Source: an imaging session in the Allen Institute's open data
# A motor cortex neuron that fires after the drink, and so earns the next one

In a brain-computer interface, a neuron is supposed to fire first and the reward is supposed to follow. In this mouse the order was mostly reversed. The neuron that controlled the water spout for most of the session was switched on by drinking. It then burst every few seconds, for up to a minute, while the mouse went on licking. When one of those bursts spilled into the next trial, the spout arrived quickly and the cycle began again. When the bursts died away, the cell could stay silent for nearly three minutes while trial after trial failed.

Near the end came 26 successes in a row, which looks like learning. Yet the cell's response to each drink had shrunk by then, and the whole image had drifted brighter. And another neuron, in control earlier that afternoon, had earned water just as fast without one detectable burst.

## The circuit and the task

The cells lie 125 micrometres deep in primary motor cortex, in upper layer 2/3, in a seven-month-old male mouse. Excitatory neurons in this line make the calcium indicator jGCaMP8s, which brightens when they fire. The experimenter picked 23 cells, which were imaged about 19 times a second. Activity is given as a percentage above resting brightness.

Each trial began with a sound, with the spout 7 millimetres away. Whenever one chosen cell was brighter than a threshold, the spout stepped closer. Nine steps within ten seconds made water available, and about three of them came even if the cell never crossed the threshold. The spout then stayed at the mouth through a pause of several seconds, which included a pulse of blue light. After that, the next trial could not start until the cell had been quiet for half a second. In published work on this task, mice raised the chosen cell's activity about twofold within 40 trials, while most neighbours changed little (Daie and colleagues, 2026, a preprint).

Here, after four minutes of rest, two cells took turns. The "first cell" controlled block 1, which lasted 8 minutes and gave 17 successes in 34 trials. The "bursting cell" controlled block 2, which lasted 25 minutes and gave 51 successes in 77 trials. Block 1 therefore shows what the bursting cell does when nothing depends on it. All numbers below come from this one session unless another source is named.

## The first cell was silent while it was in control

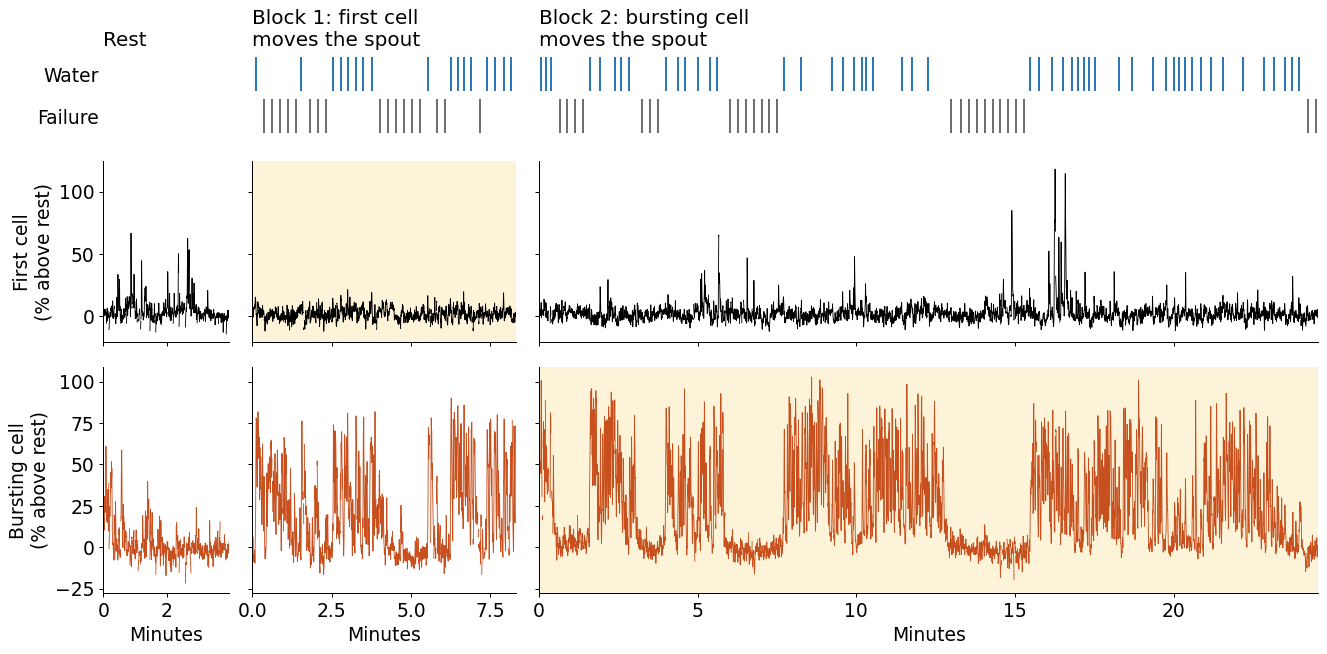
The figure follows both cells through the session, with shading where each controlled the spout. The first cell produced 10 calcium events during rest, counting rises of at least 25% above the background shared by all cells. It produced 21 in block 2, the largest more than doubling its brightness. During its own block it produced none.

The spout arrived anyway, because it crept part of the way unaided and the threshold lay within the measurement noise. The signal was above it in 9% of images, and 93% of these crossings lasted only one or two images, far shorter than the cell's real events. Scrambling the images in time and replaying an approximation of the spout's rule still gave about 12 successes, the same as replaying them in their true order. Small adjustments of the threshold, spanning only 5%, mattered greatly: 10 of 14 trials succeeded at the lowest setting and none of 8 at the two highest.

The shared background may have helped. In the first four seconds of a trial it was about 2% brighter before successes than before failures (p about 0.01), whereas the cell's own signal did not differ. The brightening could, however, also be a response to the approaching spout.

The silence need not mean that conditioning suppressed this cell. Leaving aside the bursting cell, the average neuron fell from 1.2 events a minute at rest to 0.3 in block 1 and 0.5 in block 2. The task may put the cortex in a state that disfavours these cells. They may also have been picked because they happened to be active at rest.

## Drinking switches the bursting cell on for up to a minute

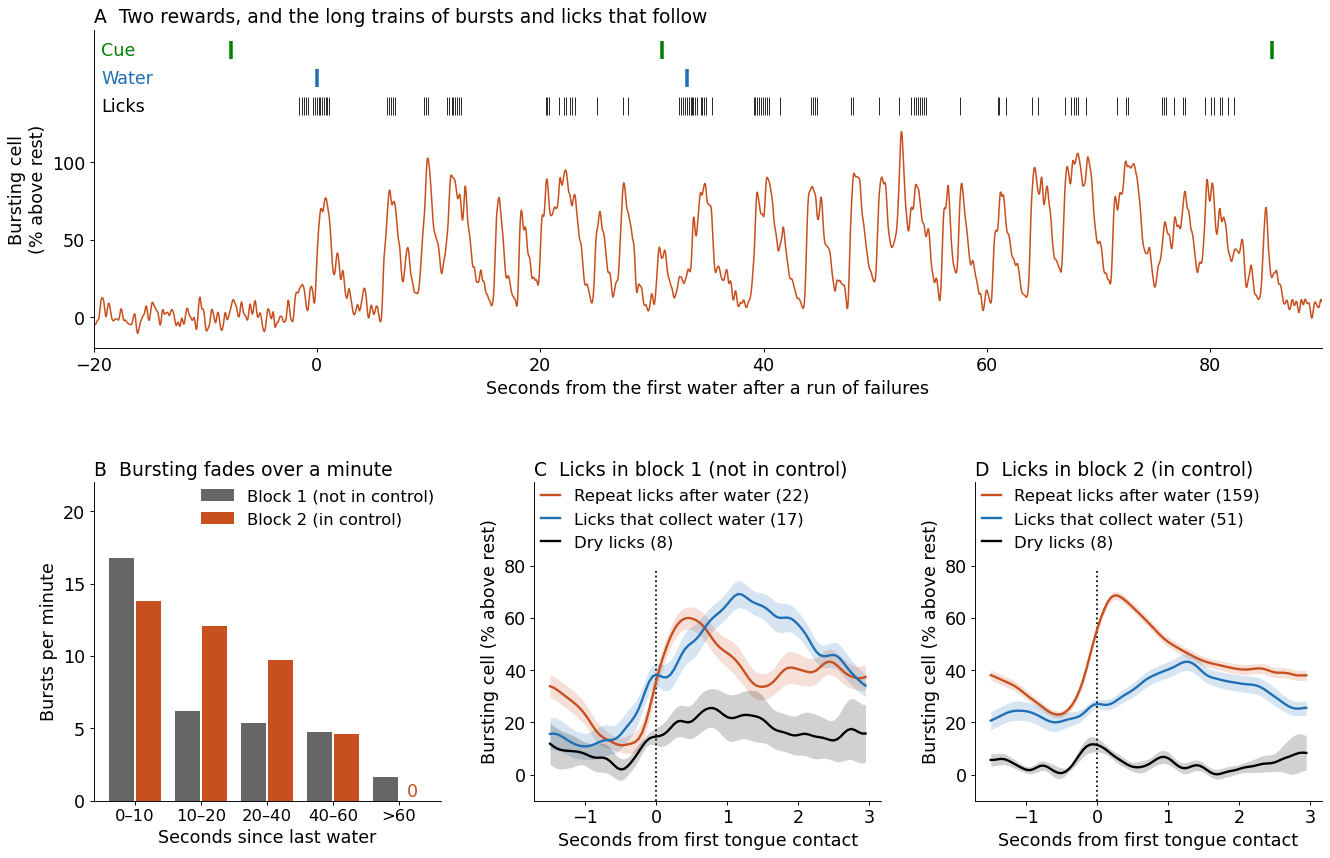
The bursting cell gave only a handful of bursts in four minutes of rest, counting peaks at least 30% above baseline. In block 1 it gave nine a minute, although it controlled nothing. Taking control barely changed this: block 2 had ten a minute. A typical burst reached 70% above rest and lasted 1.2 seconds. Bursts came about 3.4 seconds apart, too irregularly to be called a rhythm.

Their timing followed the water (panels A and B). In block 1, the cell averaged 63% above rest in the 1.5 seconds after a reward, against 20% when reward times were shifted at random (p < 0.001). It burst 17 times a minute in the first ten seconds, about five times a minute after 40 to 60 seconds, and about twice a minute after that. In block 2 it did not burst once in the 222 seconds that lay more than a minute from the last reward, although there its silence was also what kept the water away. Across both blocks it had five silences of one to nearly three minutes, and each ended with a drink.

In block 2 the response had three parts: a burst during drinking, a lull from about two to five seconds, and then the long train. Because the signal falls back between bursts, the train cannot be the slow decay of one calcium load. Something drives the cell again and again.

That something is not the background, with which the cell was essentially uncorrelated (0.1 or less in both blocks). Nor is it brain movement. The tissue shifted about 3 micrometres during drinking, but half a micrometre or less on average during the later bursts.

## The cell follows the licks that come after the water

The mouse did not stop licking when it had collected its reward. It returned to the spout in 181 short bouts, typically three licks each, as late as 47 seconds after the water. The cell averaged 60% above rest in the first second of these repeat bouts (panels C and D). In block 2 that was nearly twice its response at the start of the much longer bouts that collected water, but in block 1 the two were alike, at 54% and 49%. In repeat bouts its rise began about 0.2 seconds before the tongue touched, so that touch cannot be the trigger. In block 2, 74% of the later bursts fell within 0.75 seconds of a lick, against 49% expected by chance.

Licking as such was not enough. On 16 occasions the mouse stretched to touch a spout that had not yet arrived, and got nothing. During these dry bouts the cell averaged only 13%, although they held more licks than the repeat bouts did. The task exaggerates this contrast in block 2, where an active cell would have pulled the spout in. In block 1, three dry bouts within about 15 seconds of a drink drove the cell to 40%, while five later ones averaged 10%. How recently the mouse has drunk may therefore matter as much as the kind of lick.

The arrival of water is not the whole explanation either. The cell often began to rise during the licks just before delivery. In block 1 it also burst 19 times in mid-trial, before the tongue had touched the spout at all.

The likeliest reading is that the cell takes part in a particular mouth action that follows drinking, such as short licks to clear leftover water from the lips or spout. The minute-long "memory" would then lie in a wet mouth and the behaviour it prompts, with no need for the cortex to hold it. This is a guess, since the face videos were not available. It fits what is known of tongue and jaw motor cortex, where neurons distinguish lick directions and also fire with small jaw movements (Mayrhofer and colleagues, 2019). Grooming with the forepaws remains possible.

## Each reward sets up the next trial

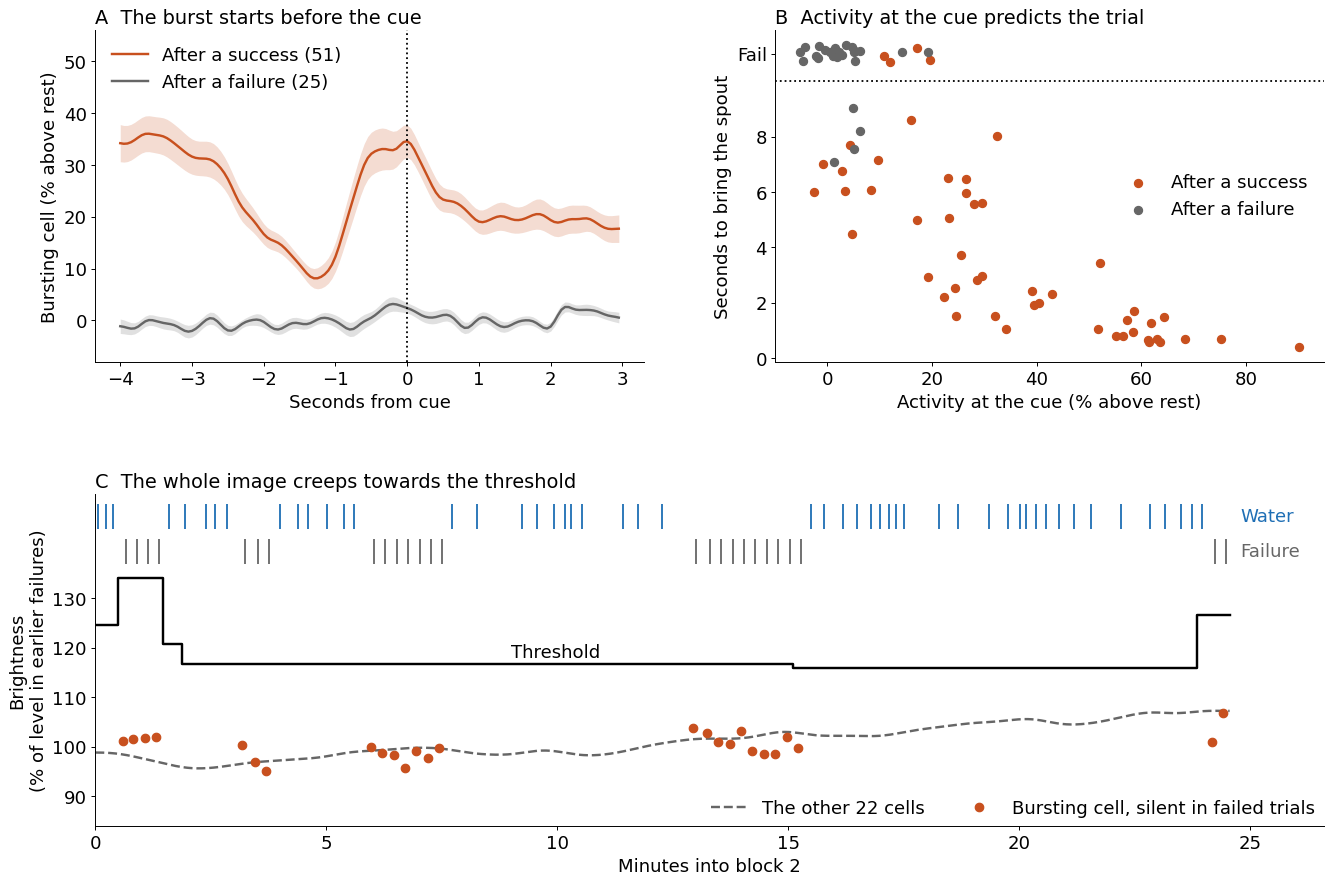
Once this cell controlled the spout, its habit closed a loop. After a success, 46 of 51 trials succeeded. After a failure, only 4 of 25 did (p < 0.001 against shuffled order), and those four took seven to nine seconds. The contrast was already there before the late winning streak, at 21 of 25 against 3 of 23. All 26 trials that finished in under three seconds followed a success.

The link was the cell's state when the cue sounded. If it was already more than 25% above rest, all 30 trials succeeded, in a median of 1.5 seconds. Otherwise 21 of 47 succeeded, in a median of 6.1 seconds. Among successes, activity at the cue predicted the time taken with a rank correlation of −0.85 (panel B).

Averaged over trials, this activity resembles preparation (panel A). After a success, the cell dips to 8% about 1.3 seconds before the cue and climbs to 32% before the sound. But the task's own rule can produce that shape. The apparatus waits for a pause in the burst train and sounds the cue about 0.8 seconds later, often just as the next burst arrives. After a failure, with no train running, the cue moved the cell by only a percent or two.

The mouse showed no sign of being able to summon a burst when it needed one. From 1.5 seconds after the cue until the first lick or the end of the trial, the cell gave no bursts in a total of 304 seconds. Trials took up 31% of the block but held only 5% of the cell's above-threshold signal. The rules exaggerate this contrast, since trials begin in pauses and a burst soon ends them. They cannot explain the long runs of failures, in which one burst would probably have been enough.

The loop also had a cost, because the bursts that won trials held up the next cue. The median wait from reward to cue grew from 7 seconds in block 1 to 16 in block 2, and reached 52. These waits took up 60% of block 2, and over half of that time went on waiting for the cell to fall quiet. The silent cell and the bursting cell ended up earning the same 2.1 rewards a minute.

## The winning streak came as the image brightened

The mouse won 25 of the first 49 trials in block 2 and then 26 in a row. The cell did burst more often during the streak, 13 times a minute against 10, but water was also coming nearly twice as often. Each drink drove it less. Its response in the 1.5 seconds after water fell from 52% in the first third of rewards to 31% in the last. Its burst rate in the 15 seconds after water fell from 16 a minute before the streak to 12 during it. The drinking bouts shortened too, from 16 licks to 12, so fading thirst is a plausible cause.

What improved was the outcome of trials that began without a burst. These succeeded 6 times in 30 before the streak and 15 times in 15 during it. Part of that gap is the loop itself, since most of the earlier ones followed a failure. The seven that followed a success won three times.

Over the same block the whole field slowly brightened by about 10%, under a threshold that was almost fixed after the first two minutes (panel C). In the final silent half minute, the bursting cell rested about 5% above its level in earlier failures. The share of silent-period images that crossed that threshold level had risen from 6% to 16%.

Even so small a drift could account for a good part of the streak. When 20 earlier failed trials were replayed about 5% brighter, roughly 7 to 10 became successes, against one without the lift. Near the end the threshold was raised by 9%, and the mouse won once more and then failed its last two trials. The cause of the brightening is unknown, and could be optical or physiological. A small learned rise in steady firing cannot be excluded, but the brightening was not special to the controlling cell.

## The surrounding tissue marks the start of licking, then dims

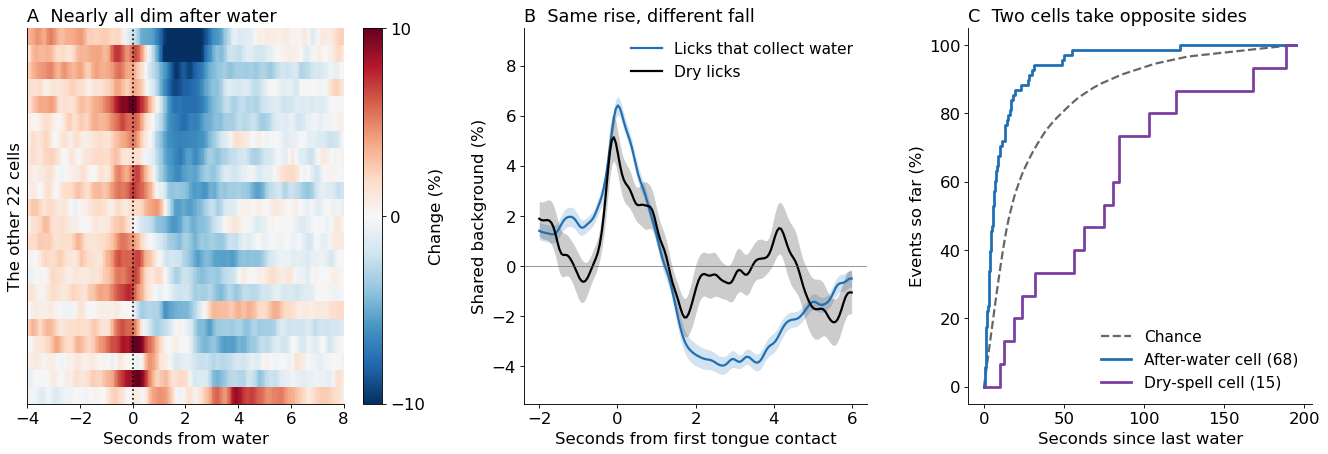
The other 22 cells fired rarely, and their average signals were dominated by a shared background that probably comes from the surrounding mesh of axons and dendrites. This background rose by 4 to 5% at the start of a lick bout, peaking around first contact. The rise was as large for dry bouts as for rewarded ones (panel B). So the local tissue registered the dry licks that the bursting cell largely ignored.

After water the background fell to about 5% below its mean, with a trough near two seconds, and recovered over the next several seconds. Of the 22 cells, 21 dimmed, by up to 11% (panel A). Two to three seconds into a bout, the background was down 3.8% if the bout had brought water and 0.5% if it had not. Allowing for measured brain movement removed only about an eighth of the dip.

One reading is that this patch of cortex is engaged when an action starts, and receives less drive once rhythmic drinking is under way. But blood is a serious rival. Changes in blood vessels can alter two-photon fluorescence by amounts comparable to neural signals (Yogesh and colleagues, 2025). A dip that appears even in cells with no detectable events should not be taken as proof of inhibition.

## Two neighbours divide the time between them

Ten of the other cells had enough events to test against the time since water, and two stood out (panel C). One fired 63 of its 68 events within 30 seconds of a reward, where chance predicts about two thirds (p ≤ 0.01). Its median delay was 5.6 seconds, and it was the only one of the 22 that clearly brightened while the rest dimmed. It shared the bursting cell's active periods but hardly tracked its individual bursts, with correlations of about 0.2 or less in the two blocks.

The second did the opposite. Only 4 of its 15 events came within 30 seconds of water (p < 0.01), and its median event came 75 seconds after the last drink, deep in a run of failures. With so few events this result is tentative, and the cell could reflect posture or fidgeting as easily as frustrated expectation. The other eight showed no reliable preference.

The minute after a drink thus seems to be a distinct condition for a few neurons in this patch of cortex, each expressing it differently. Hand-picked cells cannot say how common such neurons are.

## What the session suggests

Operant conditioning needs a neuron's activity to make a difference to reward at a moment when the animal can vary it. Neither cell offered much of that. The first never fired detectably while in control, and water came regardless. The second fired abundantly, but 95% of its above-threshold signal came between trials, when it mostly delayed the next chance to drink. A reasonable guess is that this gave the circuit little to learn from, although one session, with no record here of earlier training, cannot show why no clear learning appeared.

The mouse sat in a tube, and neither running nor pupil size was available, so arousal cannot be separated from the mouth movements that accompany it. The blue light logged between trials began 2.2 seconds after water and lasted 1 to 11 seconds. It was apparently meant for optogenetic stimulation, but whether the mouse carried a light-sensitive protein is not recorded. It also followed failures, when the background fell by 1 to 2% at its onset, so it may prolong the dimming. But both the first burst and the dimming began before it, and the end of the lull did not track the end of the light, so it does not explain them.

The firmest result is the behaviour of the bursting cell itself. Before and after it was given control, this upper-layer motor cortex neuron was tied to drinking and its aftermath. Connecting it to the spout turned that existing tie into streaks of success and failure.

